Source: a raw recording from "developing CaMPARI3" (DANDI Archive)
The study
CaMPARI is a fluorescent calcium sensor that violet light converts permanently from green to red while calcium is high. Its fluorescence also dims reversibly when it binds calcium. To develop CaMPARI3, the authors expressed CaMPARI1 and candidate variants in mice with viral vectors and compared them by two-photon imaging of visual cortex.

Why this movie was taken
It is one of many recordings for comparing variants. Living mouse phpV14-3 (P60, sex not recorded) expresses CaMPARI1 variant 14 after retro-orbital injection of a PHP.N-capsid virus. Imaging is at 950 nm, 100 µm deep by the recording's name, during visual stimulation of unrecorded type and timing. Left: fluorescence; darker means more calcium. Right: same area, fall below each pixel's 85th percentile in this clip, in noise units (1 black, 16 white); white means dimming. Clip time runs 0-59.6 s, 150 frames about 0.4 s apart, each averaging 12 raw frames (6983-8782 of 9640; 30 Hz), so 0 s is not the recording's start. It is a 172x172 px crop of a 512x512 field, enlarged 2-fold and smoothed; crop and excerpt were placed using the authors' traces, not at random. Motion and bleaching are uncorrected and, like noise mottle, stray light or vessel shadows, can show. Scale not recorded; orientation may be rotated or mirrored.

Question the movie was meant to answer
Does this variant's fluorescence change in living visual cortex during visual stimulation, and if so where, when and for how long?

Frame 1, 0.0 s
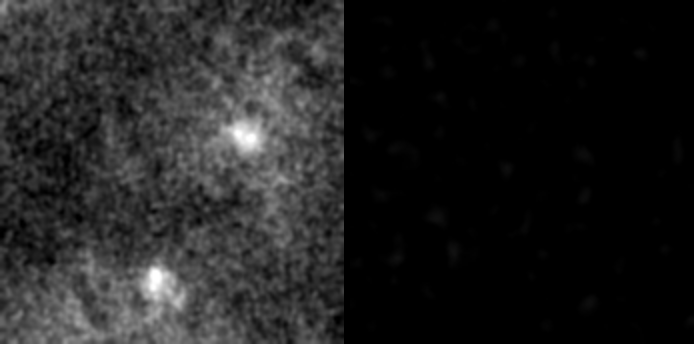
Layer 1 to upper layer 2/3 of mouse visual cortex, about 100 µm down, is a felt of axons and dendrites (neuropil) with scattered neuron cell bodies. Systemically delivered virus has made some of these cells express CaMPARI1 variant 14. When a neuron fires, voltage-gated channels admit calcium, which pumps and exchangers then clear over a second or so. Calcium binding to the sensor's calmodulin domain dims its fluorescence reversibly, so activity should appear here as darkening followed by recovery. Permanent conversion to red needs violet light as well and is not what this clip measures.

Two compact structures stand out, one in the upper part of the tissue and one lower down, the latter with a fainter rounded body beside its brightest spot. They are probably strongly expressing cell bodies, though without a scale, thick processes or bright aggregates remain possible. The haze around them is probably weakly labelled neuropil, and the darker zones may be poorly labelled tissue or vessel shadow.

Both structures are bright and the dimming map is almost black, with only faint, scattered mottle at noise level. The sensor is therefore near its upper range for this clip, consistent with low calcium and little firing. One frame cannot show whether the stimulus is on, or whether either cell responds.

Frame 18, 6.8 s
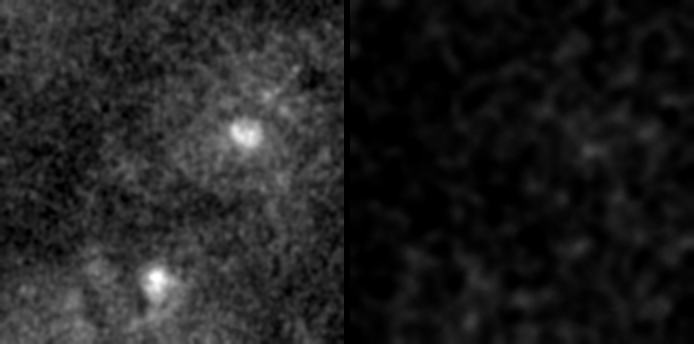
The labelled tissue dims slightly and broadly by 6.8 s, but neither bright structure gives a clear calcium response of its own. The dimming map stays near noise until about 3 s, rises faintly across the tissue at 4.4 s, falls back at 5.6 s, then becomes stronger and more widespread, mostly around the upper structure and in the lower tissue.

Shared input, from the stimulus or from arousal, could depolarise many axons and dendrites at once, and the summed calcium would darken the neuropil like this. Tissue movement is at least as likely: at 6.8 s a thin process, probably a dendrite or axon, becomes distinct beyond the upper structure, while the faint body beside the lower one fades. Calcium-driven dimming would not readily bring a neurite into view, but a small shift in depth from breathing or body movement would. Whether the dimming lasts and then recovers without such changes in anatomy should help separate the two.

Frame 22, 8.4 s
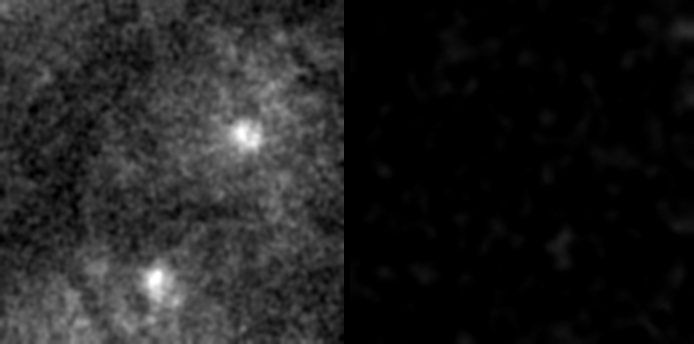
The broad dimming reverses: it persists, perhaps slightly stronger, at 7.2 s, weakens by 7.6 s, and is nearly gone by 8.4 s. Calcium itself can be cleared that fast, but the sensor may not follow: purified CaMPARI1 releases calcium at 0.29 per second, a time constant of about 3.4 s (PMC6202339). Recovery in little over a second therefore counts somewhat against a burst of shared neuropil activity, unless variant 14 lets go of calcium faster than its parent.

The anatomy recovers on the same schedule. The thin process beyond the upper structure is distinct until 7.2 s, then fades and is lost by 8.4 s, while the faint body beside the lower structure returns. Both bright structures hold their position, so the tissue probably moved mainly in depth and then settled back. This strengthens the movement explanation for much of the dimming. Arousal or locomotion can both shift the brain and drive cortical activity, so a calcium contribution remains possible.

Neither bright structure shows a separate dimming and recovery, so there is still no clear response from a single cell.

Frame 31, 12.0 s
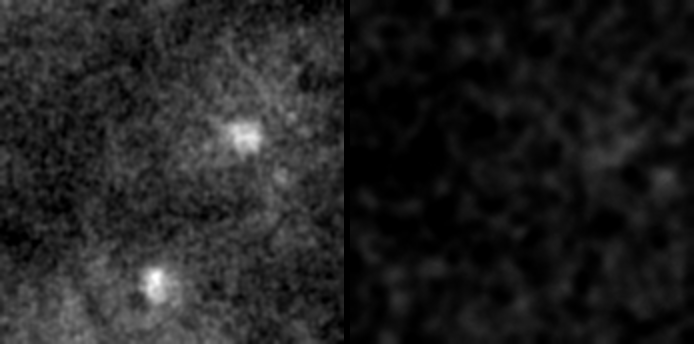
The labelled tissue dims broadly again at 12.0 s, and the anatomy points to another shift in depth more than to a wave of calcium. After staying near noise through 8.8 s, the dimming map rises weakly at 9.6 s, falls back by 10.4-10.8 s, and climbs clearly between 11.2 and 12.0 s, most in the neuropil beside the upper structure.

The upper structure itself dims a little more than its surroundings from about 9.2 s and stays slightly dimmed between the two rises, while the neuropil nearly recovers. If it is a neuron, a small calcium rise could do this, but the change is only a few percent.

At 12.0 s a long thin process comes into view beyond the upper structure, on a different path from the one seen at 6.8 s, and the faint body beside the lower structure fades. A small bright spot, perhaps a neurite crossing the plane, also appears near the upper structure and leaves a gap in the surrounding dimming. Calcium binding would dim the sensor, so it does not readily explain newly visible structures.

The upper structure looks broader and less round, probably because a different slice of it is in focus, which could also explain its slight extra dimming.

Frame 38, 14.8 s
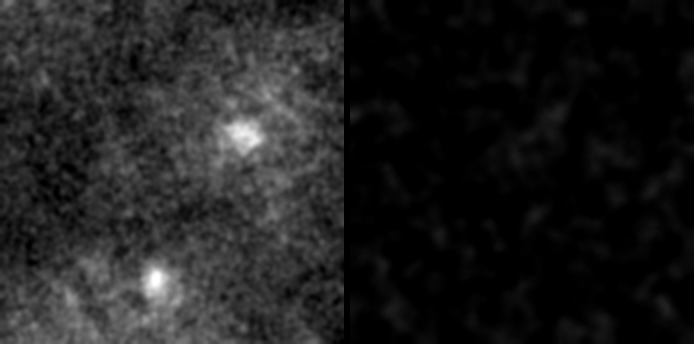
The labelled tissue recovers from its second broad dimming: the signal persists at 12.4 s, weakens by 12.8 s, and is low by 13.6 s, apart from a slight return near the upper structure at about 14.0 s. The lingering dimming changes side, from the neuropil between the upper structure and the nearby bright spot at 13.2 s to the opposite flank at 14.0-14.8 s, before reaching noise level. Local axon or dendrite activity could explain such patches, but a source that moves around the structure is also what a changing focal plane would give.

The anatomy again changes alongside it. The small bright spot fades as the dimming lifts, and by about 14.0 s thin oblique processes, probably neurites, become more distinct just beyond the upper structure, which shifts between lobed and compact outlines. The tissue has therefore probably drifted toward a slightly different plane instead of returning exactly to the earlier one. Newly visible neurites alongside little dimming also mean that their appearance alone does not predict how much the tissue dims.

Both structures stay bright, and the upper one regains most of its small loss by 14.8 s, so there is no clear response from a single cell. A repeat of broad dimming without a known stimulus time cannot be called visually evoked.

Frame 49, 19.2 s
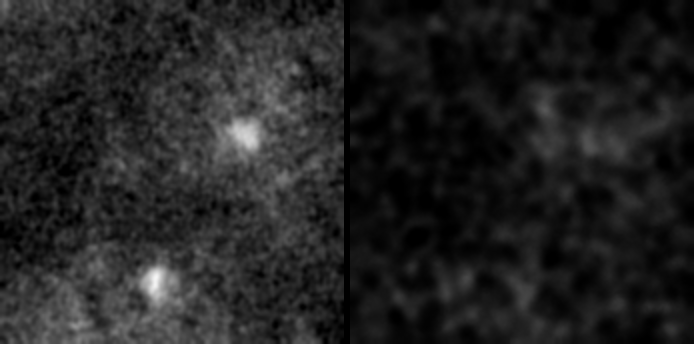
The labelled tissue dims briefly at 16.0-17.2 s, recovers, and then begins a third prolonged broad dimming between 18.4 and 19.2 s. The brief one, deepest at 16.4 s, nearly matches the second broad dimming around the two bright structures but is shorter and weaker elsewhere. A patch in the neuropil beside the upper structure outlasts it and persists weakly until 18.4 s, barely above the mottle, so it is not a convincing local calcium event.

At 19.2 s, dimming is already deeper than in any earlier episode and is strongest over the upper structure, which looks duller, making it a candidate for calcium entry in that probable cell. It is still part of a tissue-wide change, however: the lower structure and its surroundings dim too.

The oblique neurites, sharp at 17.6-18.4 s, blur at 19.2 s, and the faint body beside the lower structure fades relative to its surroundings, as it did in the first two broad dimmings. Calcium could darken both, but that repeat suggests a depth shift accompanies this dimming as well. Separate recovery of the upper structure would favour calcium.

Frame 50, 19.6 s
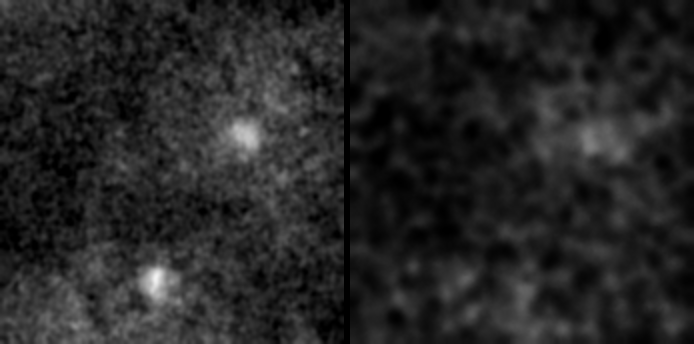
The third dimming deepens within one frame interval (0.4 s) and concentrates on the upper structure, making this the best candidate so far for calcium entering a particular cell. The patch over that structure strengthens and joins with dimming in the neuropil on one side, while the structure itself looks slightly smaller and duller. If it is a cell body, firing would admit calcium through voltage-gated channels, and calcium binding would darken the sensor there. The adjoining patch could be its dendrites or neighbouring neuropil.

The equally conspicuous lower structure dims too, but only about as much as the tissue around it, whereas the upper structure clearly exceeds its own surroundings. Signal loss therefore has a tissue-wide part that reaches both structures, plus an extra part confined to the upper one. The faint body beside the lower structure stays weak, and both structures hold position, so sideways motion is not obvious. A small tilt or depth shift could still dim one structure more than the other. The dimming is only rising, and its recovery has not yet been seen.

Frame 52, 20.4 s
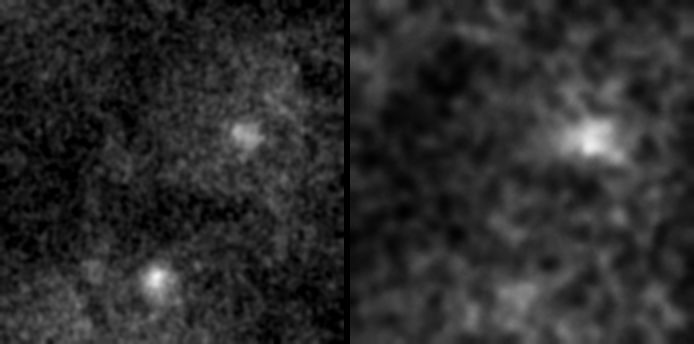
The upper structure keeps darkening through 20.0 and 20.4 s, so this is now a strong candidate for calcium building up in one labelled cell. The dimming has grown for at least 1.2 s and is centred on the structure, far above the weaker dimming in the surrounding tissue. If this is a neuron, a train of spikes could produce this gradual rise, with calcium entering faster than pumps remove it and binding more of the sensor. Slow sensor kinetics could also stretch the rise.

The patch has short extensions, perhaps proximal dendrites or active neuropil, but noise and smoothing limit that reading.

The lower structure still looks bright, yet it dims by about as much as its surroundings, and one flank dims more. The whole tissue is therefore losing signal, but the upper structure loses about twice the fraction lost nearby, so shared loss alone cannot explain it. Focus change is not excluded: the upper structure looks more lobed, and the faint body beside the lower one remains weak. The dimming has not yet recovered, and its link to the stimulus is unknown.

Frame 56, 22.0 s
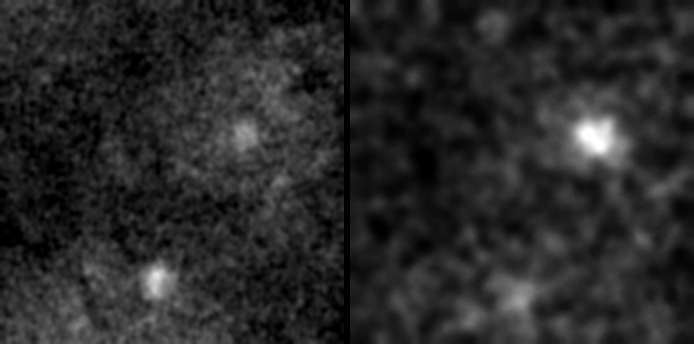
The upper structure now dims separately from the tissue around it, which strengthens the case for calcium in one labelled cell. Its dimming deepens through 21.2 s and stays strong at 22.0 s, almost 3 s after onset, while the broader dimming passes its peak near 20.8 s and begins to thin out. The structure looks small and dull, yet its position holds. If it is a neuron, continued firing could keep calcium entry ahead of clearance; slow unbinding from the sensor could also prolong the signal. The map is at its ceiling in the core, but the fluorescence itself bottoms out at 21.2-22.0 s, so the response has probably reached its peak.

A faint strand runs from near the structure at 21.2-21.6 s and then weakens. It could be an active dendrite, but it barely exceeds the mottle.

The lower structure dims roughly as much as its surroundings, with a stronger patch on its flank, where the faint body has faded. That body blurs further by 22.0 s, so focus probably drifts somewhat, and a local depth change remains possible until the upper structure recovers.

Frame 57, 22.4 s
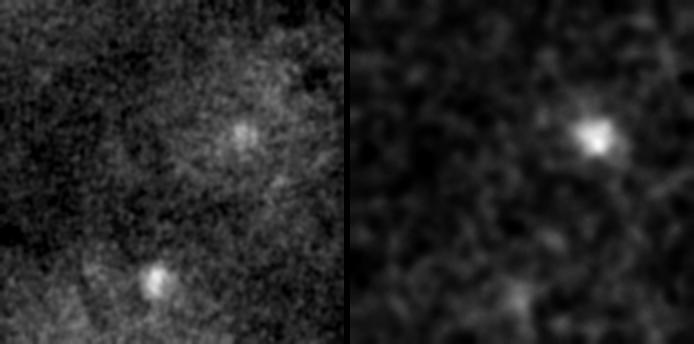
The upper structure may be starting to recover: its dimming slips just below the map's ceiling, and its fluorescence rises slightly. If this is a neuron, pumps and exchangers may now be removing calcium faster than it enters, letting the sensor unbind and brighten. The structure itself still looks small and dull, so most of the bound sensor has probably not yet been released. One 0.4 s step is also close to frame-to-frame flicker.

The surrounding neuropil, the lower structure and the patch on its flank lose dimming too, so part of the fall is shared by the tissue. The neuropil has so far given up only about a third of its peak dimming, and the upper structure stays far more strongly dimmed, more than 3 s after onset. Both structures and the blurred body beside the lower one hold their positions and look much the same, so no new focus shift obviously explains the change. A lasting, separate recovery would support calcium clearance.

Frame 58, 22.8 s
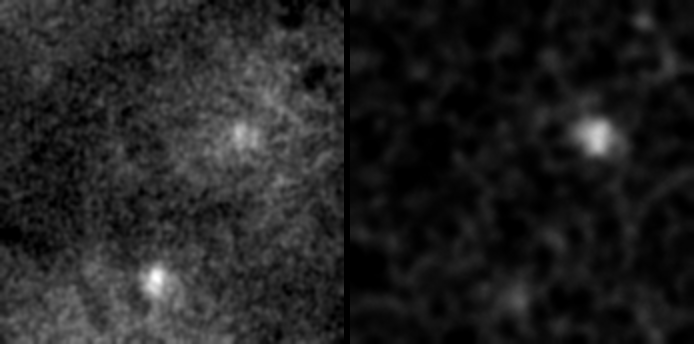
The upper structure keeps recovering: its dimming drops again, now clearly below the map's ceiling, so the fall spans two consecutive frames and looks less like flicker. If this is a neuron, firing has probably slowed or stopped, and calcium is being cleared as the sensor unbinds and brightens. The structure itself looks slightly brighter, but its dimming remains far above that of the tissue, about 3.6 s after onset. Recovery is therefore slower here than in the neuropil, as expected if this cell took up more calcium or kept firing longer. Slow unbinding of this variant could also contribute.

The neuropil and the patch flanking the lower structure fade further, and the lower structure brightens, so some of the change is still shared. Faint oblique neurites beyond the upper structure are somewhat clearer, which could be returning focus as well as falling calcium. Both structures hold position, but a depth shift is not excluded.

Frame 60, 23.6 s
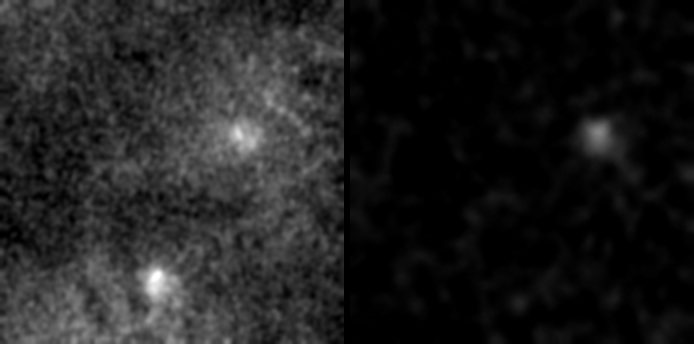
The upper structure keeps recovering and is now the only place still clearly dimmed, which makes calcium clearance from one labelled cell the leading explanation. Its dimming falls at both 23.2 and 23.6 s, to a little over half the map's range about 4.4 s after onset, as the structure regains brightness. If it is a neuron, pumps and exchangers are probably outpacing calcium entry, with the sensor releasing calcium gradually. Residual firing or slow unbinding could each explain why the signal outlasts that of the neuropil, which is now near noise. The patch flanking the lower structure has almost vanished too.

An oblique neurite beyond the upper structure is distinct again by 23.2 s, much as before the third dimming, yet the upper structure is still dimmed. If the focal plane has indeed returned, a depth shift alone would not readily explain this remaining signal, though a local shift is possible. Recovery is incomplete, and the link to the stimulus remains unknown.

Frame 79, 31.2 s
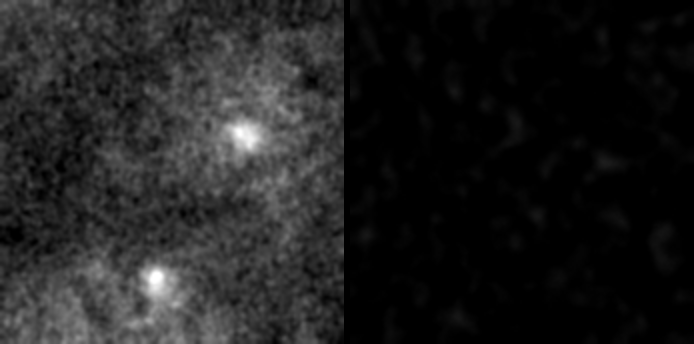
The upper structure completes its recovery, as expected if one labelled cell has cleared its calcium and the sensor has unbound it. Its dimming is a weak, elongated remnant at 24.8 s that still stands out at 26.0 s, shrinks to a trace at 27.2 s and reaches noise level by about 28.0 s, while the structure regains its brightness. The whole episode thus lasted about 9 s: a rise over 2-2.5 s, a peak at 21-22 s, and a decay over roughly 6 s, with a time constant near 3 s. Purified CaMPARI1 releases calcium with a time constant of about 3.4 s (PMC6202339), so if variant 14 resembles its parent, sensor unbinding could account for the long tail without continued firing. Tapering activity could do so too.

The neuropil reached noise level near 24.4 s, so the last 3-4 s of recovery belong to the upper structure alone. The tissue then stays near its upper range to 31.2 s, when the mottle returns only faintly. Reversibility rules out bleaching or cell loss. A thin, branching neurite becomes distinct between the two structures at 27.2 s and fades afterwards without dimming, so slight focus drift probably continues without mimicking the response. Calcium remains the leading explanation, but a local shift is possible and the stimulus link unknown.

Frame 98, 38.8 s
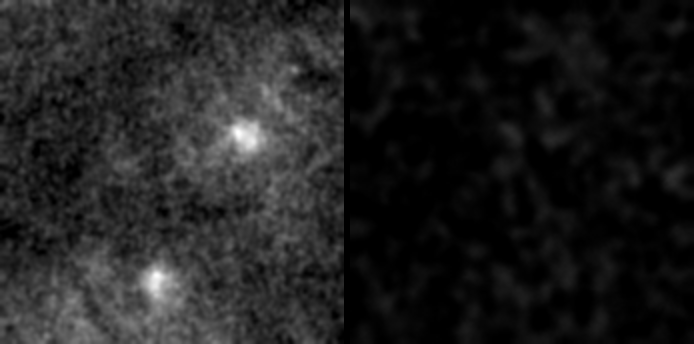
The upper structure stays bright, showing at most the faint tissue-wide changes, for about 11 s after its recovery, consistent with a labelled cell at low calcium and firing little. The earlier response was therefore a discrete episode that left no visible lasting loss of signal. Without stimulus times, this quiet stretch could be a gap between stimuli or stimuli that do not drive this cell.

The surrounding neuropil sits closest to its upper range at 33.6-35.2 s. It then dims faintly at 36.4 s, recovers by 37.6 s and dims slightly again at 38.8 s, in scattered patches beside the upper structure and in the lower tissue. By then the core of the lower structure dims slightly more than its surroundings, too weakly and too late in the interval to call a response. Weak shared activity of axons and dendrites could cause the broad changes, but so could small movements: an oblique neurite beyond the upper structure comes and goes. These changes are far weaker than the earlier broad dimmings and barely exceed noise, so none is yet a convincing calcium event.

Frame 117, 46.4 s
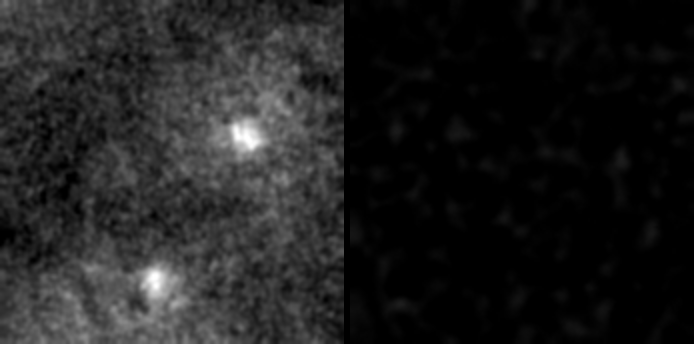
The lower structure dims on its own for the first time, a small candidate for calcium entry in that probable cell. The faint neuropil dimming of 38.8 s is nearly gone by 40.0 s, but the lower structure's core stays dimmed, is deepest at about 40.0 s, a loss of roughly 7%, and recovers by about 41.6 s. A few spikes could admit this much calcium, with the sensor releasing it after the neuropil has recovered. The change is weak, however, and a slightly different slice of the structure in focus would look similar: the faint body beside it is indistinct at 38.8 s and clearer at 40.0-42.4 s.

The upper structure stays bright, now for about 18 s since its recovery, as expected if a labelled cell is holding calcium low and firing little. The tissue stays near its upper range so late in the clip, which argues against appreciable bleaching.

An even weaker, scattered rise at 44.0-44.4 s includes both structures and fades by 46.4 s, while the faint body weakens again. That parallel favours a small depth shift over shared calcium entry. Without stimulus times, neither change can be tied to vision.

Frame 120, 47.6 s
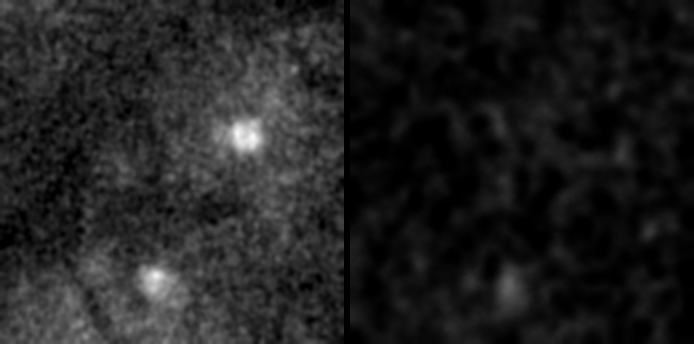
The lower structure begins to dim more than its surroundings again, a possible onset of calcium entry in that probable cell. A faint patch over it at 46.8 s strengthens at 47.2 and 47.6 s, already exceeding its small local dip near 40 s, while its brightest part becomes duller. If this is a neuron, early firing could admit calcium through voltage-gated channels and bind more sensor with each frame. The upper structure stays bright, with less dimming than the neuropil around it, so the two would be active at different times.

The signal is still well below the upper structure's earlier peak, and the surrounding neuropil dims weakly too. Movement could explain it: the patch covers mainly the structure's core and one flank, while a spot at its opposite edge stays undimmed. The structure also changes from elongated to broader, and the upper one becomes more compact, suggesting a small shift in position or depth. Continued growth centred on the structure, then recovery, would favour calcium.

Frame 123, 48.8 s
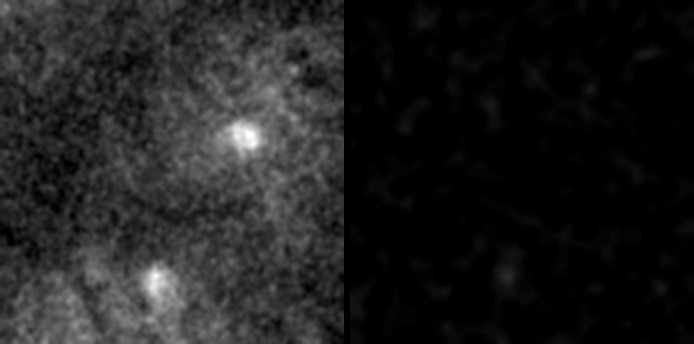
The lower structure's dimming grows slightly to a peak at 48.0 s, centred on its core, then falls at 48.4 s to a faint remnant at 48.8 s. At its peak the structure has lost about a tenth of its signal and reaches a little under half the map's range, far weaker than the upper structure's response. If this is a neuron, a few spikes could admit a little calcium, with pumps and exchangers then clearing it as the sensor unbinds and brightens.

The surrounding neuropil loses its faint dimming faster: it is near noise at 48.8 s, when the lower structure's core still stands out. A lag of this kind fits a small local calcium event read by a slowly unbinding sensor. The case remains weak, because as the signal fades the lower structure changes from broad back to elongated while the upper one becomes more oblique, and a small shift in position or depth that then reversed could explain much of this. Recovery is incomplete at 48.8 s, so a local calcium event is possible but unproven. The upper structure stays bright throughout.

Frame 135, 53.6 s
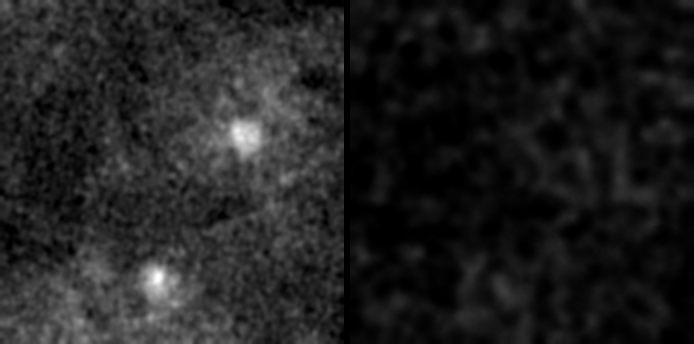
The lower structure's weak response, if it was one, tails off slowly: a faint remnant over its core persists to about 50.8 s and merges with the mottle by 51.2-51.6 s. The neuropil is already near its upper range at 49.2-49.6 s, so the remnant is briefly local. From its peak this recovery takes about 3 s, which slow sensor unbinding could produce, but the signal is close to noise and a slightly different slice of the structure would do the same.

The labelled tissue then dims faintly and broadly, with little change from 51.2 to 52.8 s and a clearer rise at 53.6 s. Shared activity in axons and dendrites is possible, but a thin neurite comes into view between the two structures at 53.6 s while the faint body beside the lower one weakens, again favouring a depth shift. Both bright structures dim with the tissue, losing about 6%, only slightly more than their surroundings. A change shared by both is no evidence of renewed calcium entry in either probable cell.

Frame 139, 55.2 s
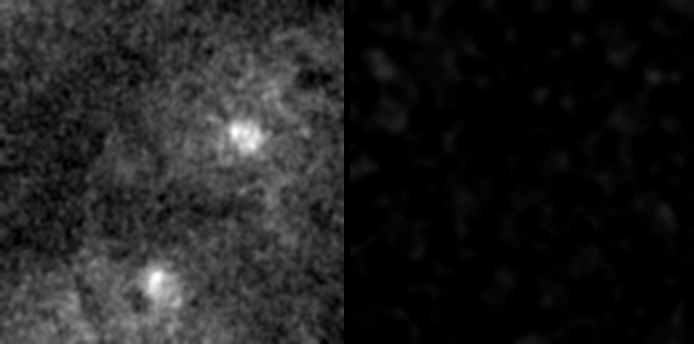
The labelled tissue recovers from its latest faint dimming and returns close to its upper fluorescence range. The signal persists at 54.0 s, weakens at 54.4 s and is near noise by 54.8-55.2 s. Recovery in about a second is quick for calcium leaving this sensor family, since purified CaMPARI1 has a release time constant of about 3.4 s (PMC6202339), although variant 14 could be faster.

Focus drift remains the simpler explanation: the thin neurite between the two structures fades at 54.0 s and is lost by 54.4 s, while the faint body beside the lower structure is clearer by 55.2 s. These anatomical changes run alongside the recovery, as in the first broad dimming.

The upper structure dims and recovers with the tissue, losing about 7% at 54.0 s and regaining most of it by 55.2 s, so it shows no separate calcium entry. A small patch over the lower structure is slightly stronger than its surroundings at 54.0 s and lingers faintly at 54.8-55.2 s. Such a weak, largely shared change is not a convincing response from that probable cell.

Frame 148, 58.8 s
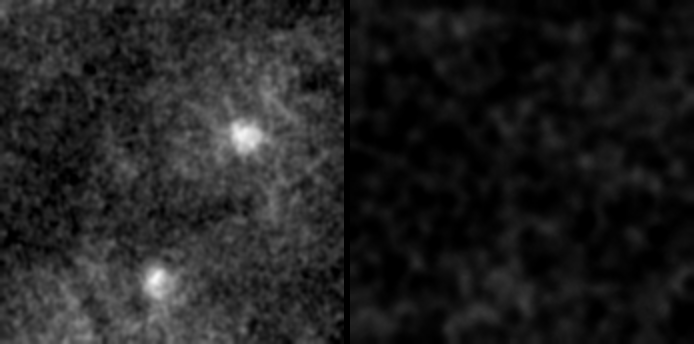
The labelled tissue holds near its upper fluorescence range for most of this interval, then dims faintly and almost everywhere between 57.6 and 58.4 s, slightly more in the lower tissue by 58.8 s. Weak shared calcium entry into axons and dendrites could do this, but another depth shift fits better. Through 57.6 s the faint body beside the lower structure is clear, as at earlier undimmed moments; by 58.8 s it has faded and the lower structure looks more compact, while fine oblique neurites sharpen beyond the upper structure. Calcium binding would not bring neurites into view.

The lower structure dims only slightly more than its surroundings, and the upper one no more than its own. The upper structure is still bright about 30 s after its recovery, so that probable cell shows no second strong response. Its single episode of about 9 s remains the only strong candidate for calcium in one cell, and without a repeat or known stimulus times it cannot be tied to vision.

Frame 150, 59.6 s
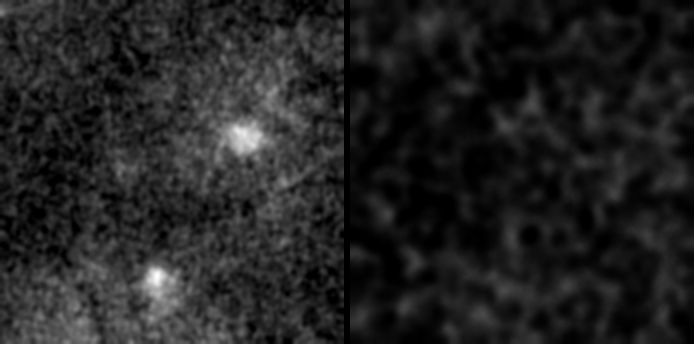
The labelled tissue dims a little further at 59.2 and 59.6 s, continuing the faint, broad change that began near 58 s, and the clip ends before any recovery. Shared calcium entry into axons and dendrites could cause this, but the anatomy again points to a small depth shift. The fine neurites close to the upper structure blur, while a thin oblique neurite farther out becomes distinct; the upper structure broadens and the lower one becomes more elongated. Some of the dimming beside the upper structure lies near where those fine neurites faded, so loss of focus could account for it.

Neither probable cell dims clearly above its surroundings. The clip therefore ends with one strong candidate calcium response, the upper structure's episode from about 19 to 28 s. It shows that fluorescence there can fall and recover, but one unrepeated event without stimulus times cannot establish a visual response.

